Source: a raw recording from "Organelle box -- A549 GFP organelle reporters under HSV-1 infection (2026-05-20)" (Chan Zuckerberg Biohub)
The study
Live A549 human lung adenocarcinoma cells, each well carrying one GFP-tagged organelle marker, are filmed uninfected or with mCherry-tagged herpes simplex virus 1 (HSV-1) at MOI 3. The collection allows organelles, cell shape, nuclei and viral signal to be followed together.

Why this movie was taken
It is one of 14 infected fields with the EEA1 marker; 9 uninfected fields (well D4) are the controls. Nobody chose it for what it shows. Four panels of one field: top left, GFP-tagged EEA1 (early endosome marker), maximum projection that may not span the cells' whole depth; top right, label-free phase, one plane; bottom left, the virus's mCherry, which fills infected cells, one plane; bottom right, Hoechst (DNA), one plane. Spinning-disk confocal, 0.349 µm per pixel. Only 3 frames, at 0, 3 and 6 h after virus was added; later frames, with no cells in focus, were cut. Cells can move, divide or detach unseen between frames. Fluorescence has fixed contrast and gamma 0.7; the brightest parts can saturate. Bleaching, drift and focus are uncorrected. Fields of one well may overlap and are not independent replicates.

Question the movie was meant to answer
Do the EEA1 signal, cell shape, nuclei and viral mCherry change over the first 6 h after virus is added, and if so, how and in which cells?

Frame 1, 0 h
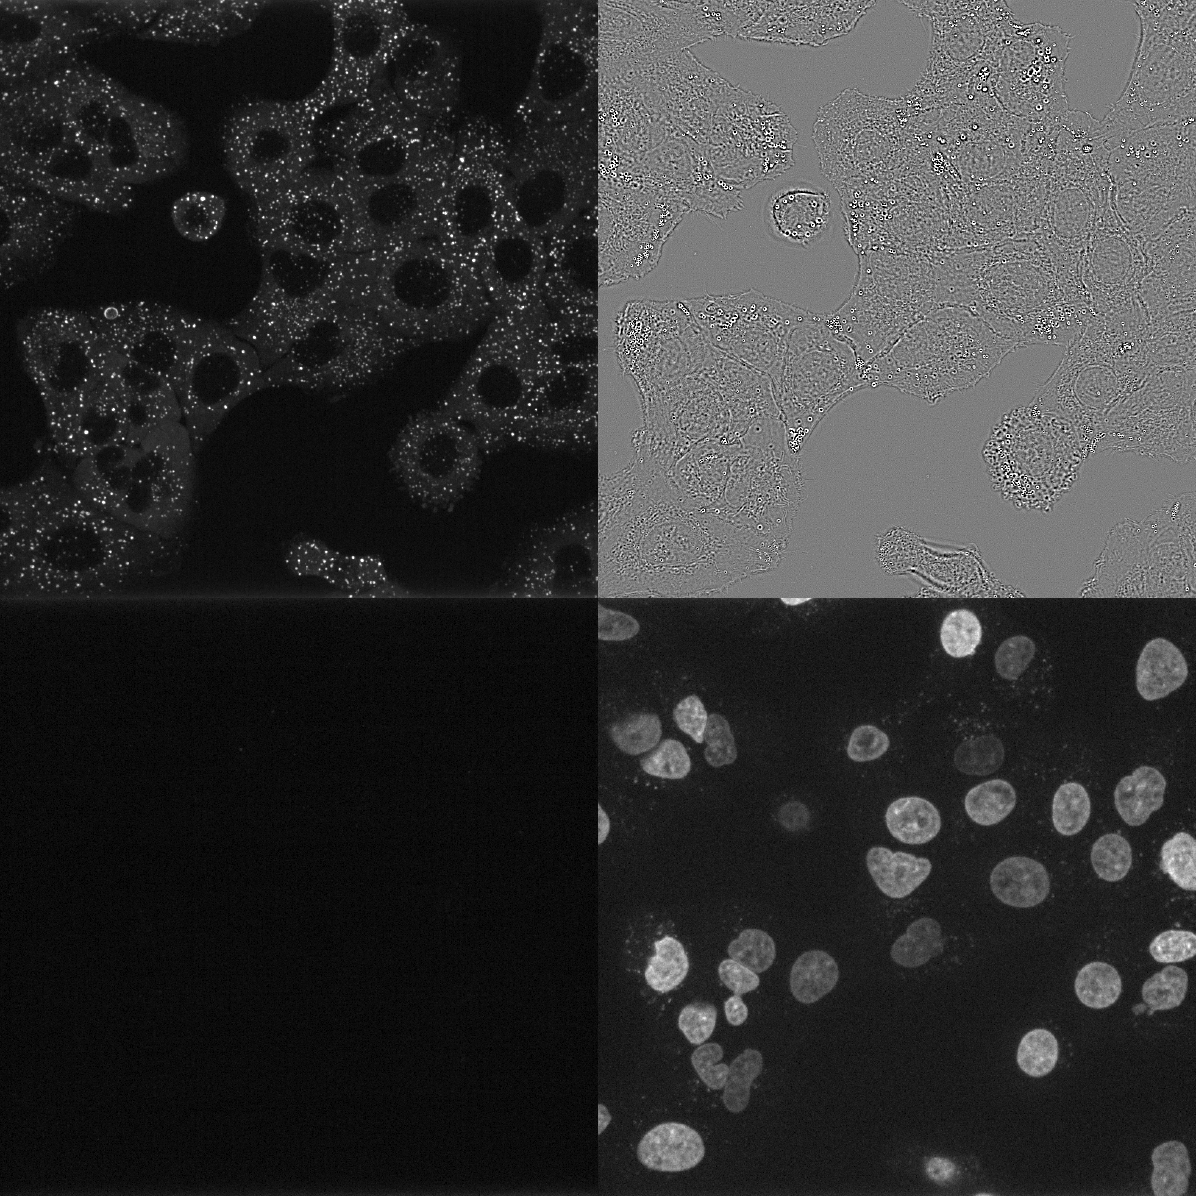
These A549 lung carcinoma cells are at the start of exposure to HSV-1, and none yet makes detectable viral mCherry. They grow as flat epithelial islands with bare substrate between them. EEA1 is a Rab5 effector that binds PI3P on early endosomes and tethers them for fusion, so its GFP tag marks where incoming cargo is sorted. Here it labels many small puncta dispersed through the cytoplasm, over a weaker diffuse haze that is probably the cytosolic pool. One larger ring at an island's edge suggests a swollen endosome with EEA1 on its rim.

From other work, HSV-1 enters by fusing at the plasma membrane or after endocytosis. Its capsids then travel along microtubules to the nucleus, where viral genes are expressed in a cascade and replication compartments can displace host chromatin. The dark mCherry channel therefore means no detectable reporter yet, not that virions are absent.

Most nuclei are smooth ovals with textured chromatin, the interphase state. Some are lobed or clustered, with small nuclear fragments nearby, so irregular nuclei predate any viral effect. One isolated cell is already rounded, with EEA1 puncta packed around its nucleus; it could be weakly attached, dying or near division, and its faint Hoechst may just reflect a nucleus out of the plane.

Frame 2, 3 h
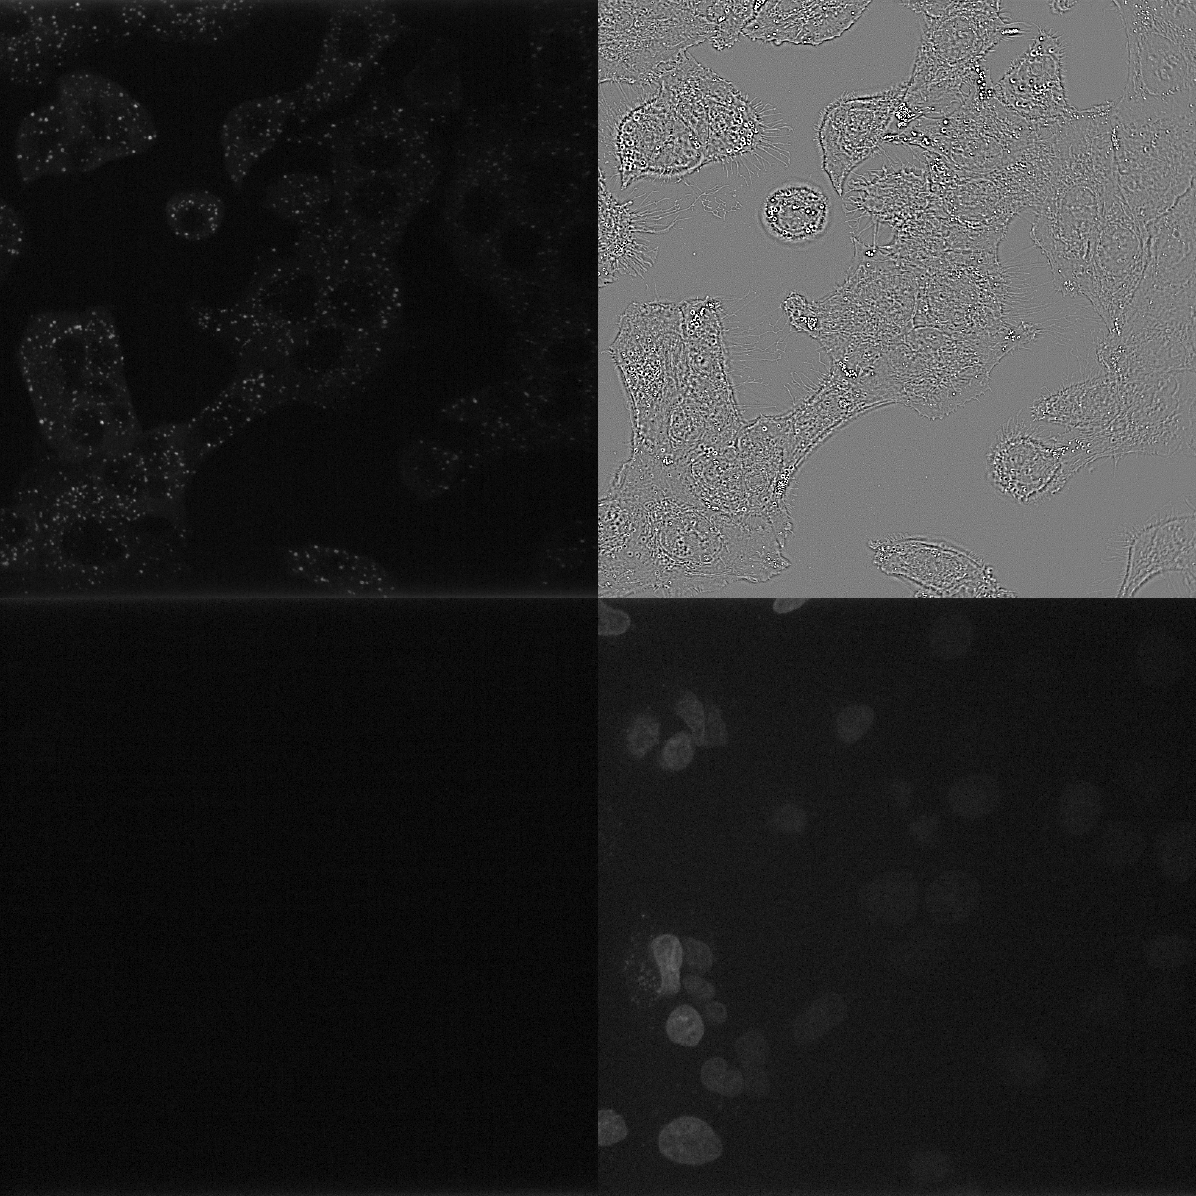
The cells have pulled in their margins, and the islands are loosening. The upper-left group and the central island have withdrawn from substrate they covered at 0 h, leaving fine retraction fibres, which form where adhesions hold while the cell edge retreats. A gap has opened between the lower-left pair and the central island. This suggests actomyosin contraction outpacing adhesion. Uninfected fields instead close their gaps over the same 3 h, so ordinary growth and migration do not explain it. An early HSV-1 effect is plausible, but something else particular to this well remains possible.

No cell makes clear mCherry, but this is weak evidence. Hoechst has fallen to about a fifth of its 0 h level on the left and a twentieth on the right, far more than in uninfected wells. The single imaging plane therefore probably missed most cells, and faint mCherry could be missed with it. A trace over the upper-left group is close to noise and no stronger than granule autofluorescence in uninfected cells. Retraction is thus visible before the reporter is, without proving that viral expression had not begun. EEA1 remains punctate where it can be read, so early endosomes persist; its fading, also strongest toward the right, is not evidence of endosome loss.

The isolated round cell is still round and undivided, making imminent division less likely. One lower-left nucleus is now more elongated and waisted, perhaps squeezed as its cell narrowed.

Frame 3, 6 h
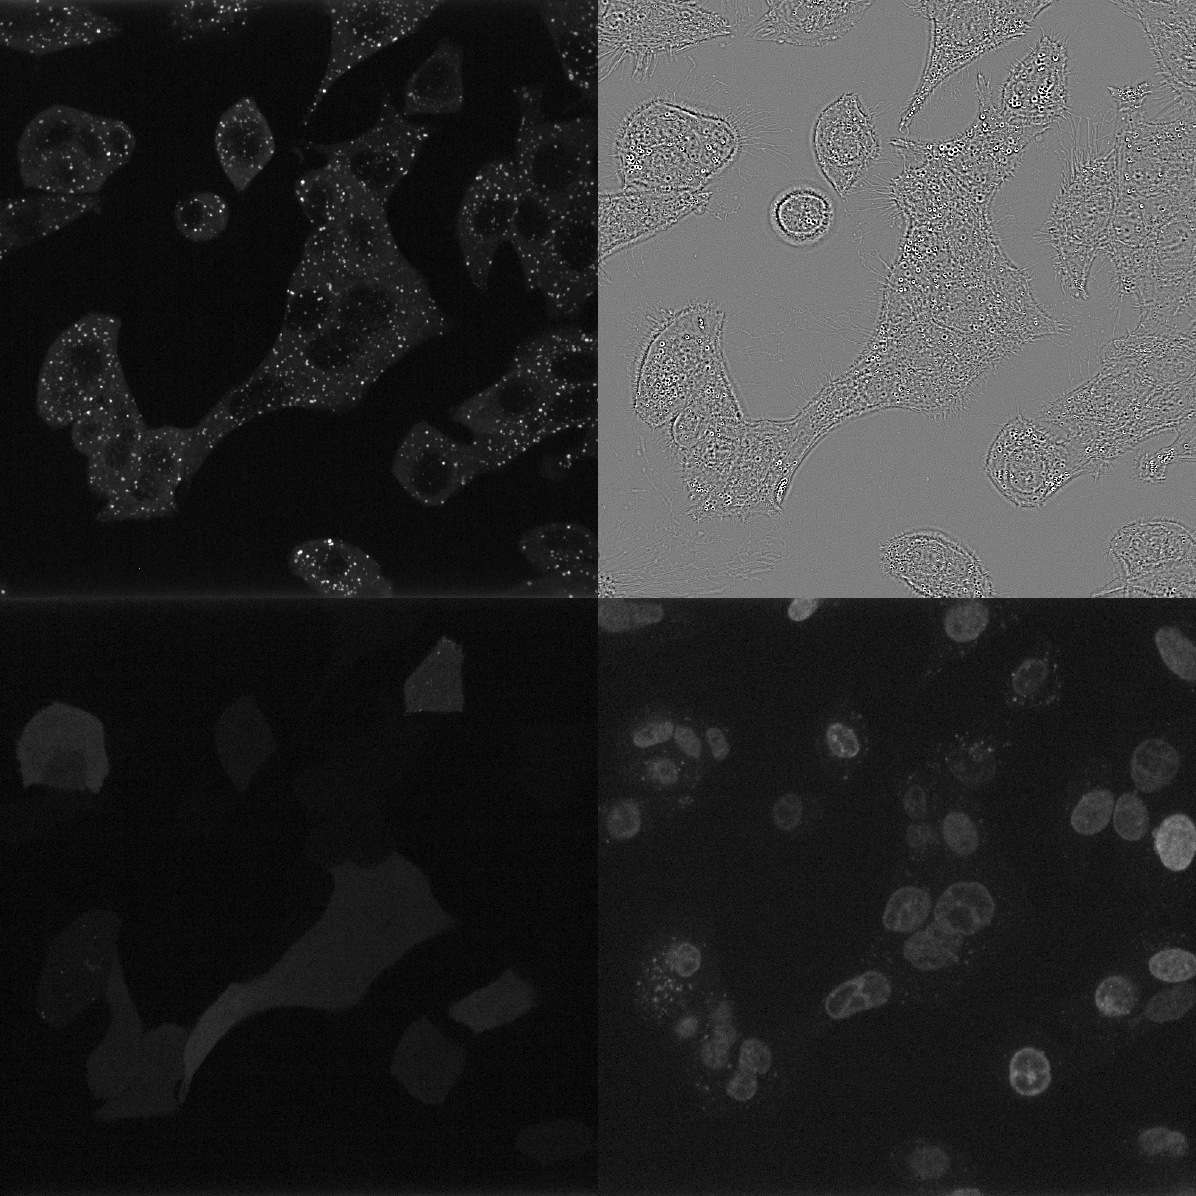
HSV-1 gene expression is now visible: by 6 h many cells fill with mCherry at very different levels. It is strongest in an upper-left cell, a small polygonal cell near the top, part of the central island and several lower cells. It is weaker in the spindle- and lens-shaped cells, the upper central island and one right-hand cell. Levels step at many cell borders, so neighbours differ in timing or strength of expression; onset can differ by more than 3 h between cells even at MOI 5 [PMC5671993]. The round cell is at the detection limit and the rest of the right-hand island stays dark, which does not prove them uninfected.

In several positive cells, Hoechst now outlines the nuclear rim and strands around dark voids, clearest in an elongated nucleus of the central island and a lower-right nucleus. In those two, voids take up about a quarter of the interior, more than is usual at 0 h or in uninfected nuclei at 6 h. This suggests replication compartments displacing chromatin, as in Vero cells after about 4 h [PMC6832731], though large nucleoli could contribute.

EEA1 stays punctate in most positive and dark cells. Puncta are sparser in some of the brightest cells, especially the small polygonal one, but cell thickness and focus could cause this. EEA1 and Hoechst partly recover, most on the right, supporting focus as a main cause of their earlier fading.

Retraction continues, separating the right-hand island and a spindle-shaped cell from the central island. A right-hand cell without visible mCherry also trails fibres, so visible mCherry is not required. The lower-left corner cells have left, by migration or detachment, leaving retraction fibres.

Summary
HSV-1 delivers its genome to the nucleus, where viral genes are expressed in a cascade, while EEA1 marks the early endosomes that sort incoming cargo. At 0 h the A549 cells formed broad, flat islands with many EEA1 puncta, mostly smooth oval nuclei and no detectable mCherry. By 3 h many cells had withdrawn their edges, leaving retraction fibres, without clear mCherry. EEA1 and Hoechst were very dim in that frame, probably largely because of focus, so weak mCherry could have been missed. By 6 h many cells expressed mCherry at very different levels, the islands had broken into narrower groups, and cells had vacated the lower-left corner. Cell cover fell from roughly three-quarters of the field to little more than half. Several mCherry-positive cells had nuclei with Hoechst at the rim and in strands around dark voids, consistent with replication compartments displacing chromatin. Early endosomes remained punctate in most positive and dark cells. A plausible reading is that viral expression became clearly detectable between 3 and 6 h, on top of a contraction that had already begun and that is linked to the infected well.

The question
Partly answered. Viral mCherry clearly changes: not clear at 0 or 3 h, it is strong at 6 h in upper-left, top, central and lower cells, faint in several others, and undetectable in much of the right-hand island. Other fields of this well already hold one or two mCherry-positive cells at 3 h, so onset is uneven. Cell shape changes by 3 h and further by 6 h. Three infected fields lost cell cover over 6 h, while three uninfected fields gained it, one of them starting as sparse as this field. Retraction thus goes with infection, although one well per condition cannot exclude a well effect. Nuclei in some positive cells look rearranged at 6 h; uninfected nuclei mostly keep their texture, and another field of this well shows much stronger hollowing at 9 h. The 3 h frame is too dim to time this here. EEA1 persists as puncta. Fewer are detected at 6 h than at 0 h, unlike in uninfected fields, but focus changed too, so real loss is not shown.

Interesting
First, mCherry is nearly uniform across a stretch of the central island holding several nuclei at 6 h. At 0 h the probable same three nuclei lay about 26–43 µm apart, with cell borders visible among them; by 6 h they were about 15–20 µm apart. The cells may have fused, or may simply have contracted together and express similarly. Confidence in fusion is low, because a border-like line still runs among them at 6 h. A membrane label, mCherry photobleaching and blocking of the fusion protein gB would test it.

Second, retraction is visible before clear mCherry and includes cells still dark at 6 h. Uninfected cells spread instead. In HeLa cells, HSV-1 shape changes were seen only from 8–10 h [PMC6249643], so retraction by 3 h is early. Entry signalling, early viral proteins, something in the inoculum or handling could drive it. The early retraction is secure; its order relative to the first viral expression in each cell, and its cause, are not. Mock medium, UV-inactivated virus and myosin inhibition would help separate these.

Third, small Hoechst spots surround some nuclei, already at 0 h and prominently around a lower-left nucleus at 6 h. Uninfected fields show them too, so infection is not needed. They could be dye in acidic organelles, mitochondrial DNA, micronuclear debris or mycoplasma. I am confident they exist, not what they are. Co-staining for LAMP1 and TFAM, plus a mycoplasma test, would discriminate.

